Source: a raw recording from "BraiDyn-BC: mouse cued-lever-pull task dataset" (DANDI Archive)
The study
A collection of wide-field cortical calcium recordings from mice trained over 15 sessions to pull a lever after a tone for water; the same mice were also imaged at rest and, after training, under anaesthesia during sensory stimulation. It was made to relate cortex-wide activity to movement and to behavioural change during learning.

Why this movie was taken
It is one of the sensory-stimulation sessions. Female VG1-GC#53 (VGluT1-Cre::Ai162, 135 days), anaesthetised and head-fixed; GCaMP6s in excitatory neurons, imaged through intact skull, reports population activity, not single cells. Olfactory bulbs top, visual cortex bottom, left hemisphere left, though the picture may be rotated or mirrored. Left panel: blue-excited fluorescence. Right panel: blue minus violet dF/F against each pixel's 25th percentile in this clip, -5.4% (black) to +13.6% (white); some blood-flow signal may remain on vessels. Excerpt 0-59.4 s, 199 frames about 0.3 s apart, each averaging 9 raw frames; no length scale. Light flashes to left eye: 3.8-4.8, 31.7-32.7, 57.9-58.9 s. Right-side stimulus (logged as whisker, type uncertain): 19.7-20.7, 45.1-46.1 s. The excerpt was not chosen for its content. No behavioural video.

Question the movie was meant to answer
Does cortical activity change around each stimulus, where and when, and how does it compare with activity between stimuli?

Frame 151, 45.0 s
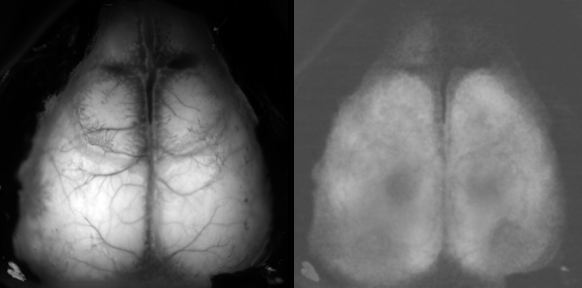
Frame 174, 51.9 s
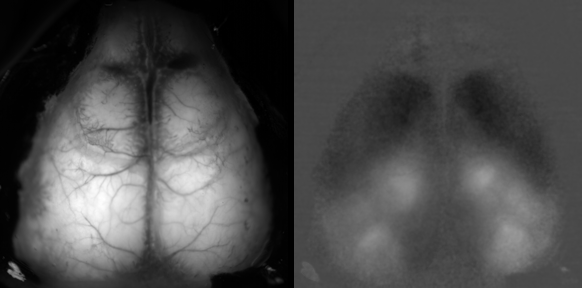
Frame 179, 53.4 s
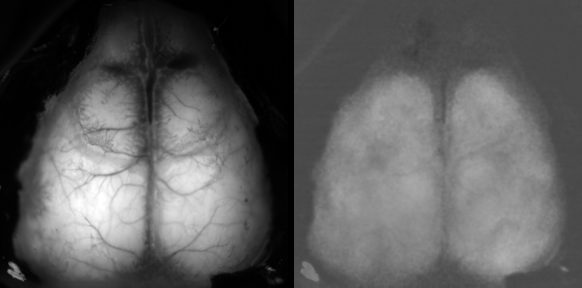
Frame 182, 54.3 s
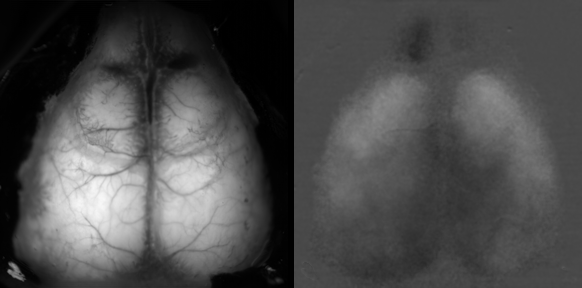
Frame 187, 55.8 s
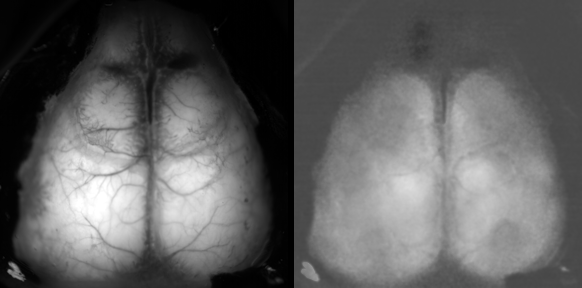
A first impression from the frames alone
A paired parietal module switches between excluded and dominant over several waves. Frames: the same two patches are darker than their surroundings at 40.5-45.6 s, are bright foci that outlast other cortex at 49.2-52.5 s, are quiet again at 54.3 s, and ignite a wave at 54.9-55.8 s. Earlier they were bright at 25.2 s and dim at 21.9 s. Inference: local excitability probably changes on a timescale of several seconds, longer than one wave, and often in both hemispheres together. Simple fatigue fits poorly because the patches restart within about 1 s of the quiet at 54.3 s. Shared thalamic drive, changing inhibition or a locally different rhythm are candidates.

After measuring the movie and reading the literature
Paired body-map spots drift against passing brain waves
In one minute from one anaesthetised mouse, a matching pair of spots on the two sides of the brain was dimmer than its surroundings for four passing waves of activity and brighter for the next four, yet it took part in all eight, and the slow drift may be partly the sensor's own slow decay.

The claimed switch in local excitability did not survive testing; a bilateral pair of patches that drifts against its surround did. This is one 59 s clip of one mouse, 29 slow waves, and the epochs were noticed by eye before they were measured.

Under this anaesthetic the dorsal cortex brightens and dims about every 2 s. Two compact patches about 37 px either side of the midline, probably hindlimb or trunk somatosensory cortex (position only), depart from their surrounding ring together. Of 15 waves where both clearly differ from the ring, 14 agree in sign. From 40.5 to 48 s both are dim in four of four waves; in the next four both are bright, and this holds for four ring sizes. Lags or gain relative to the ring do not predict it.

They are not excluded: in all four dim waves both patches rise slightly more than their ring. With four waves against four, a modest gain change could be missed. A per-wave offset predicts held-out frames only somewhat better than a per-wave gain. Excitability, thalamic drive and inhibition are untested.

The several-wave timescale is fragile. Lag-1 persistence is 0.46 (p 0.002), but removing an assumed indicator decay of 1 s leaves 0.17 (p 0.13), and phase-randomised signals with the same spectrum persist as much. One-fifth of other cortical sites do too, and the runs of 4 and 5 waves are not unusual. The dim run itself survives decay removal; one bright wave does not. No other movie showed significant persistence, with power of only 0.32-0.71.

Could the processing produce it? The blue signal alone shows the foci, and the per-pixel baseline is constant in time, so neither makes the sign changes. A small violet contribution correlates negatively with the difference. Averaging over 0.3 s hides fine lags. A short excerpt invites chance runs. Choosing foci at variance peaks inflates their rank.

The pair is an ordinary functional parcel: in 2 of 2 awake sessions of this mouse the same spots dominate and move together. Outside the foci the anaesthetised and awake maps match poorly (r 0.34), and two other anaesthetised mice gave no clear pair.

In the passages read, the source paper describes averaged evoked maps, not this. The nearest opened paper reports bilateral spontaneous hindlimb motifs in mice (PMC7026117); wave-to-wave local variation with mirrored hemispheres is also known (PMC7835516). What is left as new is a run of offsets in one animal. Several minutes in many mice, with measured indicator decay and a controlled probe of response gain, would decide.

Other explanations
(a) Varying routes of local waves alone, about 12%: fits 51-52 s (foci outlast) and 54.9 s (foci lead); against, half-rise lags are small (0.03-0.06 +/- 0.09 s), though 0.3 s frames cannot resolve finer lags, and peak and trough share sign in only 22 of 29 waves L and 20 of 29 R.
(b) Slow change of local excitability (first reader), about 4%: against, no detectable amplitude change, persistence not robust to indicator decay, run lengths ordinary. Cannot be tested here without a controlled probe or thalamic and interneuron recording.
(c) Indicator decay as the cause of the slow part: likely contributes; cannot alone explain bilateral agreement or the dim run, which survives decay removal. Decay constants were assumed, not measured.
(d) Residual blood flow, bleaching, motion or processing, about 5%: blue-only difference correlates 0.98/0.99 with the corrected one; reconstructed violet difference SD 0.25-0.28 against 1.5, but it correlates -0.44/-0.41 with the corrected difference, so a small contribution remains. The violet image itself was not available.
(e) Stimulus: the 45.1-46.1 s stimulus fell in the dim epoch and the bright epoch began 2 s after it; a delayed effect cannot be excluded with one instance. Before the 19.7 s stimulus the left focus was already rising.

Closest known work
NEAREST: PMC7026117 (McGirr 2020; opened): spontaneous forelimb, hindlimb and whisker motifs in mouse somatosensory cortex under isoflurane and quiet wakefulness, stated to be bilateral; same kind of event and probably same area; differs in voltage dye, template matching and no wave-by-wave sign. Left as new: only the run of offsets over successive waves, which is not secure.
PMC7835516 (Ming 2021; opened): burst suppression in rats; waves vary in onset and route, 36.7% of later waves stay local, 138 of 170 bursts mirror across hemispheres, thalamic TTX shifts onsets; differs in species, anaesthetic, faster rhythm, no parcel persistence.
PMC5648115 (opened): homotopic GCaMP6 functional networks in anaesthetised and awake mice from infraslow to delta; no single-wave analysis in the passages read.
PMC5328594 (opened): mesoscale motifs linked to single thalamic and cortical neurons, with excitation/depression over seconds; makes thalamic drive possible.
PMC5401891 (opened): conserved global slow-wave motifs under barbiturate; not this parcel.
Kuroki 2018 (cited by the source; not found in a check, not read): a lead only.

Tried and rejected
Fixed lag or gain to the surround (rejected). Exclusion from waves (rejected in 4 of 4 waves). A long-lived special state (not supported: decay removal, phase-randomised, site and run nulls). Haemodynamics as main cause (rejected as main, small part remains). Link to the visual patches (difference r -0.01). Findings against the parcel reading: spatial map match with awake outside the seed is only r 0.34, against 0.88 between awake sessions, and the best left match to the right seed lies about 20 px behind the left focus. Two of four foci in other anaesthetised mice hit the search-box edge, so those negatives are weak.

